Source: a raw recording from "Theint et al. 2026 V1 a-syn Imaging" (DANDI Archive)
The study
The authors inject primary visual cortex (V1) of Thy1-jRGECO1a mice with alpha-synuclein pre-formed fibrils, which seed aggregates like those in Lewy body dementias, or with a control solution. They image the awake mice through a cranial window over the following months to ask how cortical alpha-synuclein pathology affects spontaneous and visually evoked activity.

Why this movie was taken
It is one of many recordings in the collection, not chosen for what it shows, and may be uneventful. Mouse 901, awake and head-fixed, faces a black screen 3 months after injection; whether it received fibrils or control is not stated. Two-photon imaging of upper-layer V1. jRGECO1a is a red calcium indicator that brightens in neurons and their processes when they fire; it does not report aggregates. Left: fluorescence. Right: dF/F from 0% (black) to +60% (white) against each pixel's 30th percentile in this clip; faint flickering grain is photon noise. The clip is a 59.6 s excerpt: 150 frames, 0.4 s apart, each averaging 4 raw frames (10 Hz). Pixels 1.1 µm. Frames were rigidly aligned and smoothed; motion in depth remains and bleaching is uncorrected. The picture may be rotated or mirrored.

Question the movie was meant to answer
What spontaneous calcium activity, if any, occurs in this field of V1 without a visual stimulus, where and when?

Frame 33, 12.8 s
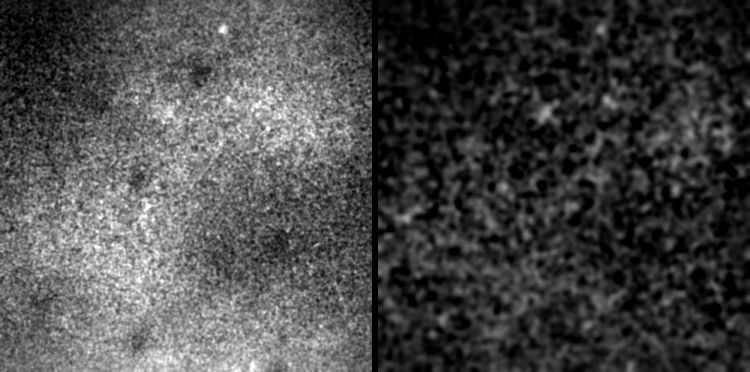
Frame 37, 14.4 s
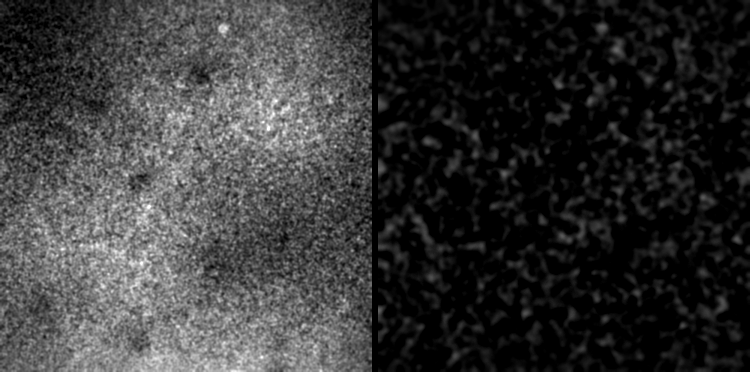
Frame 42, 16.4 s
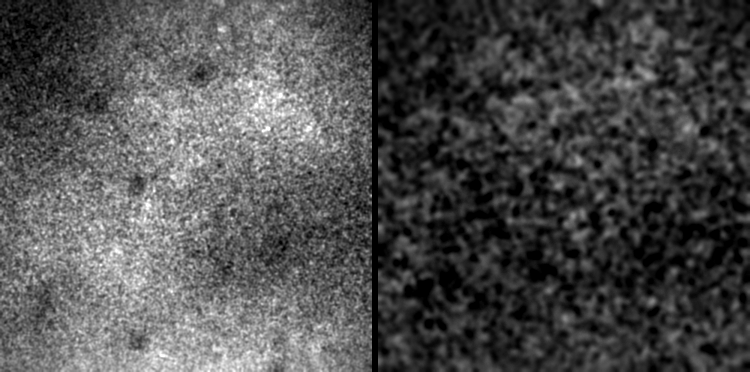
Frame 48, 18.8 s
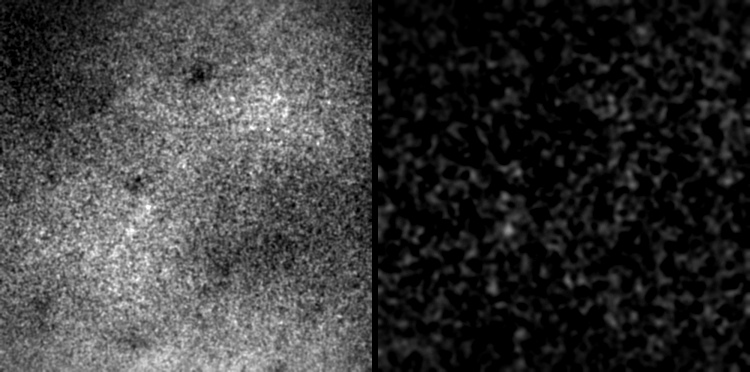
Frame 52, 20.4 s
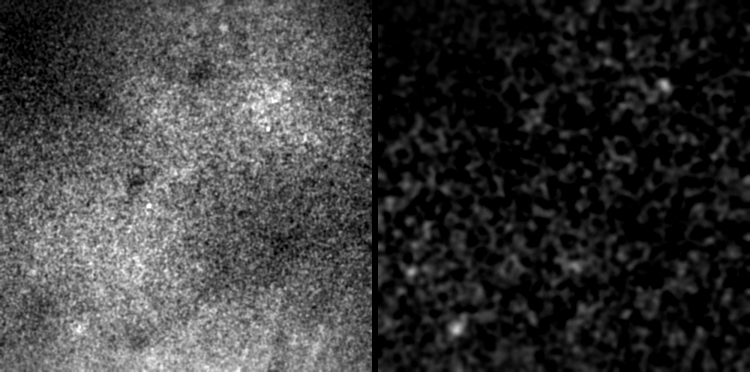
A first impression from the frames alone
One cell-sized disc stays bright for seconds, independent of the neuropil. Seen: the disc is bright over 6.4–8.0 s, most of 33.6–44.0 s, 50.8–52.0 s and 58.0–58.8 s, often with neuropil near baseline (40.8 s), and nearly merges with its surroundings between spells. Its light is therefore not only a fixed deposit. Known: jRGECO1a in Thy1 layer 2/3 cells halves in under 0.2 s, so long spells need continuing calcium entry or raised resting calcium. A filled disc without a dark nucleus can mark a cell with abnormal indicator distribution, but it can also be a soma cap or a process in cross-section. Inference: a tonically firing or calcium-loaded neuron. Slow drift in depth is the main rival, and treatment is unknown.

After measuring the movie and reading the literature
One busy neuron stands out in quiet field
In a mostly quiet patch of mouse visual cortex, one cell-sized spot brightens many times in a minute and once stays raised for about ten seconds with dips; it is probably an ordinary, very active neuron, though its firing and its health were not tested.

Untestable here: whether spikes drive this light, whether the long spell is merged transients or maintained calcium, and whether fibrils matter. The file gives no 10 Hz trace, treatment or aggregate label, and the same cell could not be found elsewhere.

What is seen concerns one cell-sized spot in one 59.6 s clip. It is about 9 µm across and is the strongest fluctuating object in a quiet field: sd 21.9 units against a 99th percentile of 9.6 at random spots. All 4 of 4 claimed spells are present, independent of the field mean (-0.05) and of the surround (0.06).

The long spell, 33.6-44.0 s, has two sides. It is not a flat plateau: 4 of its 6 dips exceed 4 background-noise sd, and a less-saturated rim shows them too. But its floor is raised. It never falls below 52.5 units for 27 frames, and none of 5000 block shuffles produced that. So scattered short flashes do not suffice. A denser or tonic bout of firing does, as would raised calcium. Because signals in these mice halve within 110-180 ms (PMC6181368), either needs continuing calcium entry (inference).

Averaging and display matter. Averaging four raw frames can merge separate transients, and clipping flattens peaks in 35 frames; neither creates the rises or dims. Each-pixel baselining affects only the right panel, which I did not use. The 60 s excerpt makes the duty cycle provisional. Depth motion is uncorrected, but the disc ignores a focus proxy (-0.07) that would have read 0.34 for a 1 px blur and 0.70 for 2 px; vessel correlations reach 0.35 but are not significant (p at least 0.08).

A filled disc is not evidence of illness: although a neighbour is a ring, 53% of 94 active cells in other movies have the same or higher centre-to-edge ratio.

How unusual is it? Spells of 2.8 s or more at half-maximum occur in 43 of 221 other strong cells, in 5 of 5 movies. Counts against ordinariness: only 4 of 221 match its duty cycle, and 6 of 221, in 3 of 5 movies, have an 8 s run. Its mean brightness over surround is at the 98th percentile. It is rare, but not alone, and such cells occur in the same mouse.

I put an ordinary, very active neuron at about 85% and a calcium-loaded or unhealthy cell at about 7%. The nearest opened work is PMC6181368; what is left as new is only this cell's behaviour. The source paper was not readable. Low interest.

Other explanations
1. Slow drift in depth (about 3%). Test: focus proxy from whole-field texture, r with disc -0.07. Positive control: blurring the static picture by only 1, 2 or 3 px in the disc's dim frames would have given r = 0.34, 0.70, 0.77, and replacing 10% of its texture 0.62. Against my reading: two vessels or shadows track the disc weakly (smoothed r 0.32 and 0.35), but circular-shift p is 0.21 and 0.14, and the lowest of all 16 tests is 0.08. Local depth change confined to this cell is not measured.
2. Calcium-loaded or unhealthy cell (about 7%). For: raised floor for about 10 s; filled when dim while the cell at (222,351) is a ring; mean brightness over surround at the 98th percentile. Against: deep dips and near-neuropil frames; centre-to-edge ratio 1.66, with 53% of 94 active cells at or above it. Health itself untested.
3. Process in cross-section (about 5%): size of about 9 µm favours a soma; no z-stack.
4. Fixed lysosomal deposit (under 1%): fixed specks are steady; this is not.
5. Noise or display artefact (under 1%): clipping shapes the peaks only.
6. Fibril-driven hyperactivity: cause, untestable; treatment and aggregates unknown. It could apply on top of the main explanation.

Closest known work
Nearest opened: PMC6181368 (passages read), Thy1-jRGECO1a mice imaged in V1: half-decay 110-180 ms by line, no nuclear filling, lysosomal accumulation. Same indicator mouse and area; there evoked responses, here spontaneous. Left as new: nothing general, only that this one cell in this clip is very active with a roughly 10 s raised spell.
PMC4846379 (passages read): jRGECO1a in V1, no nuclear filling after more than 130 days; LAMP-1 puncta with high baseline and lower dF/F; AAV half-decay 390 ms. Explains fixed specks, not this disc.
PMC8643497 (passages read): fibril-seeded mice, two-photon calcium imaging of layer 2/3 somatosensory cortex; larger whisking-related responses. Population comparison with controls, not possible here.
PMC8376248 (passages read): spontaneous activity of layer 2/3 visual cortex neurons in awake mice, GCaMP6. Same kind of preparation; the passages read do not measure ten-second spells.
PMC11785254 (passage read): fibrils alter firing and spike coherence in sensorimotor cortex; no matching single-cell calcium trace.
PMC11733020 (abstract only, not opened): hyperexcitable aggregate-bearing motor cortex neurons.
No opened passage reports the same ten-second pattern in jRGECO1a cells; its ordinariness rests on the other movies counted here and on established knowledge that a few cortical cells fire far more than most.

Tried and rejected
Focus drift by proxy, specks, vessels and bright-minus-dim map, now with a positive control. Lateral shift: centroid sd 0.40-0.45 px in bright frames. Clipping as cause of the spells: it flattens tops, but the less-saturated rim keeps the dips and duty 0.31. Filled disc as a sign of illness: typical ratio. Peak counting: 20 peaks against a 99th percentile of 17 and median 9 at random spots, so many small peaks may be noise; no event rate is claimed. Weak automatic detections in the main movie (23 of 24, score below 30) were left out of comparisons. 'Just independent short flashes': rejected for the long spell by the block shuffle.

